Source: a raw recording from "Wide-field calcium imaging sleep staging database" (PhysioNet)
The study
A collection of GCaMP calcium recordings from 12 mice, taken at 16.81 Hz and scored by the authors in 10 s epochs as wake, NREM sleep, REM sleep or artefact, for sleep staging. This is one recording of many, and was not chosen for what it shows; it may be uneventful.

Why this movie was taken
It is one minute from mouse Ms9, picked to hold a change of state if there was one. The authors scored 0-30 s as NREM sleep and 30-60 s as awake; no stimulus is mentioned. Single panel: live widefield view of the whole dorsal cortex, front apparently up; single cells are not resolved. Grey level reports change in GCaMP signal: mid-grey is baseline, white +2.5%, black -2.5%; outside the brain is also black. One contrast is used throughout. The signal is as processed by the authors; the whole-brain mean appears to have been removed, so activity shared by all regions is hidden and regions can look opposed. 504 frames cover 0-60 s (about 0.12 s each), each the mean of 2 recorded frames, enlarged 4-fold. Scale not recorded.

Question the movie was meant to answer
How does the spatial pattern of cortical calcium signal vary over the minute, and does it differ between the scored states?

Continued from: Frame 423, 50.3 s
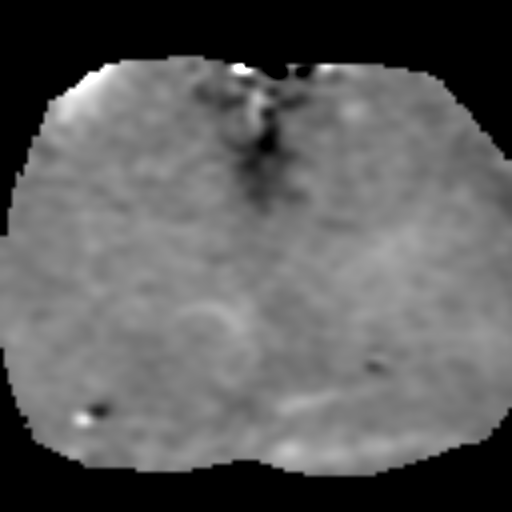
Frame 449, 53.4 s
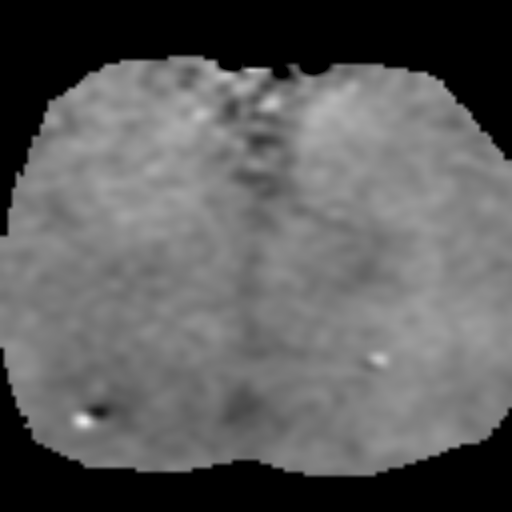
The abrupt disturbance repeats twice before cortical neurons return to near-uniform activity. At 50.5 s and again at 50.7 s the whole sagittal sinus and its confluence fall while somatosensory cortex of both hemispheres rises by about 0.4%, with the cortex almost level in the frame between. GCaMP normally decays too slowly to rise, fall and rise again within 0.25 s, so brain movement, vessel pulsation or a light change seen through mean removal is much likelier than three bursts of firing. The bright frontolateral edge fades over the same time.

From 51 s lateral cortex of one hemisphere is weakly raised on and off, and the contrast is otherwise slight. By 53.4 s frontal-motor cortex is mildly raised on both sides, with posterior cortex of the opposite hemisphere low and a small low patch in medial sensorimotor cortex of one hemisphere. This could be motor activity, but it is no larger than earlier NREM differences and shows no clear wave.

The sagittal sinus stays about 0.3% below its earlier level throughout, with small quick fluctuations on top. A sustained low fits slower venous filling or a lasting shift after the movement. Its overlap with raised frontal cortex shows that a low sinus need not accompany low frontal activity, as it did at 48.9 s.

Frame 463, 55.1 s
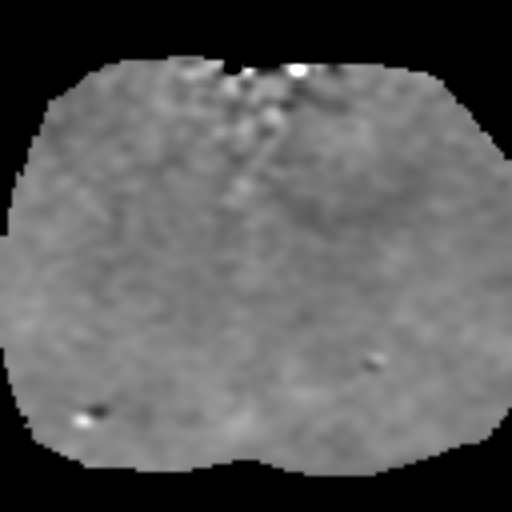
Frontal-motor neurons become more active than the rest of cortex in both hemispheres, then return toward the average within about a second, still in scored wake. The rise is roughly paired at 53.7 s and peaks at 53.8-54.0 s, at about 0.75% in one hemisphere and 0.5% in the other, the largest frontal rise so far, while visual cortex opposite is about 0.4% low. It is mostly gone by 54.9 s. At 55.1 s medial motor-somatosensory cortex of the stronger hemisphere is low, with a faint raised remnant in front. This could be a brief motor burst and its aftermath, or a residual slow-wave-like event. No raised zone is seen travelling into posterior cortex, and the same hemisphere often led in NREM.

The sagittal sinus low is strongest near 54.0 s and eases toward baseline by 55 s, with quicker fluctuations on top, so a slow vascular component and a fast one probably coexist. A thin curved branch recurs at 54.0 s, supporting a draining vein. A hidden cortex-wide calcium rise, strongest frontally, could explain vessels and cortex together; small pulsed brain movement could also contribute.

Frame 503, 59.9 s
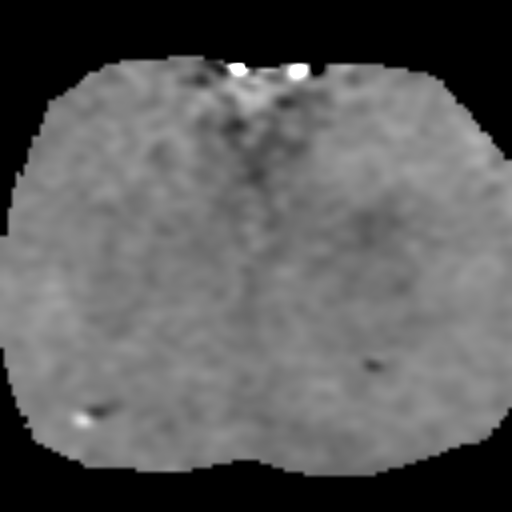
Frontal-motor neurons of one hemisphere swing below and above the average twice as scored wake ends. The sensorimotor low first deepens to about 0.45% at 55.4-55.5 s, faintly paired, and medial sensorimotor cortex stays mildly low to 57 s. Frontolateral cortex then dips by up to 0.5% at 57.3-57.5 s, motor cortex there is raised at 58.3-58.6 s, and frontal cortex rises once more at 59.8-59.9 s, ahead of a small low patch in medial somatosensory cortex. The dip and rebound resemble those near 23 s in NREM, though slower and more one-sided, and without clear travel. They could be local slow-wave-like events in a drowsy animal or movement-related firing.

The midline falls at 58.3 s as motor cortex rises, against a fixed pairing of low sinus with low frontal cortex. A hidden cortex-wide calcium rise, blood volume or slight movement could contribute.

Across the minute, both states show shallow, frontal-weighted fluctuations, often led by this hemisphere, and backward shifts occur in both, most strongly near 2 s in NREM. What differs more is the rapid opposition between the midline vessels and somatosensory cortex, common in wake and rare in NREM, which probably reflects movement more than slow-wave state.

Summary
GCaMP reports calcium entering active cortical neurons, so each patch pools many cells' firing and synaptic activity. In NREM sleep, other work shows neurons alternating between up and down states that travel as slow waves; arousal inputs suppress this on waking. Here most regions stayed within a small fraction of the display range of the cortex-wide average, with regional swings of at most about 0.7%.

In scored NREM, frontal-motor cortex dipped in both hemispheres and the low zone moved back into sensorimotor cortex (1.1-3.8 s). Weaker swings followed (15.4-18.7 s), then a dip and rebound in the same order (22.4-25.3 s), fitting slow waves. Motor cortex of one hemisphere then rose with little spread (25.8-27.6 s). Near-uniform lulls lay between.

No abrupt change marked 30 s. In scored wake, frontal rises moved back into sensorimotor cortex (31.1-32.3 and 45.5-46.4 s), and frontal-motor cortex rose bilaterally (53.7-54.0 s). Somatosensory cortex rose as the midline fell, sometimes for single frames (34.8-35.4, 42.9, 48.6-49.1 and 50.5-50.7 s). Midline, branch and posterior-edge changes, probably vascular or movement-related, were prominent, and the sinus stayed low on average from about 46.5 to 54 s.

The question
The movie answers this partly. The pattern varies mainly along the front-to-back axis, often mirrored across hemispheres but stronger in one, with near-uniform stretches. The strongest backward shift came in NREM (1.1-3.8 s), but backward shifts also occurred in scored wake, and regional fluctuation at 0.5-4 Hz was no smaller there. The clearer difference is fast: midline vessels and somatosensory cortex changed in opposite directions from frame to frame in every scored-wake epoch (correlation about -0.5 to -0.7) and hardly at all in NREM (about 0), apart from single events such as 6.7 s. A second recording of this mouse showed the same in its waking epoch, a third did not, so it probably marks movement in some waking periods rather than wake itself. Mean removal may hide the shared activity that would separate the states.

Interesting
1. One hemisphere showed about twice the frontal-motor fluctuation of the other, in both states. The same side was larger in three other recordings of this mouse, including REM sleep, and in one recording each of two other mice. That makes uneven illumination, window or indicator expression at least as likely as a difference in excitability. Sure of the asymmetry, unsure of its cause. Test: compare resting fluorescence and bilateral electrode signals.

2. The sagittal sinus line, its posterior confluence and a thin side branch changed within about 0.1 s, and somatosensory cortex rose and fell with them (35.4, 48.6 and 50.5-50.7 s). That return is faster than even the quickest transgenic GCaMP6 line usually decays (PMC4177405), so movement, venous pulsation or a light change is likelier than firing. Fairly sure the structure is vascular and the fastest pulses largely non-neuronal, unsure of the driver. Test: restore the mean, and record calcium-independent fluorescence, reflectance, breathing and body movement at a higher frame rate.

3. A frontal rise moving back into somatosensory cortex over about 0.8 s in scored wake (45.5-46.4 s), and a dip and rebound late in wake (57.3-58.6 s), resembled NREM events. They could be slow waves in a drowsy mouse, since slow waves also occur in resting wakefulness (PMC5401891), or movement-related firing. Low confidence. Test: local field potential, muscle activity and pupil recordings.

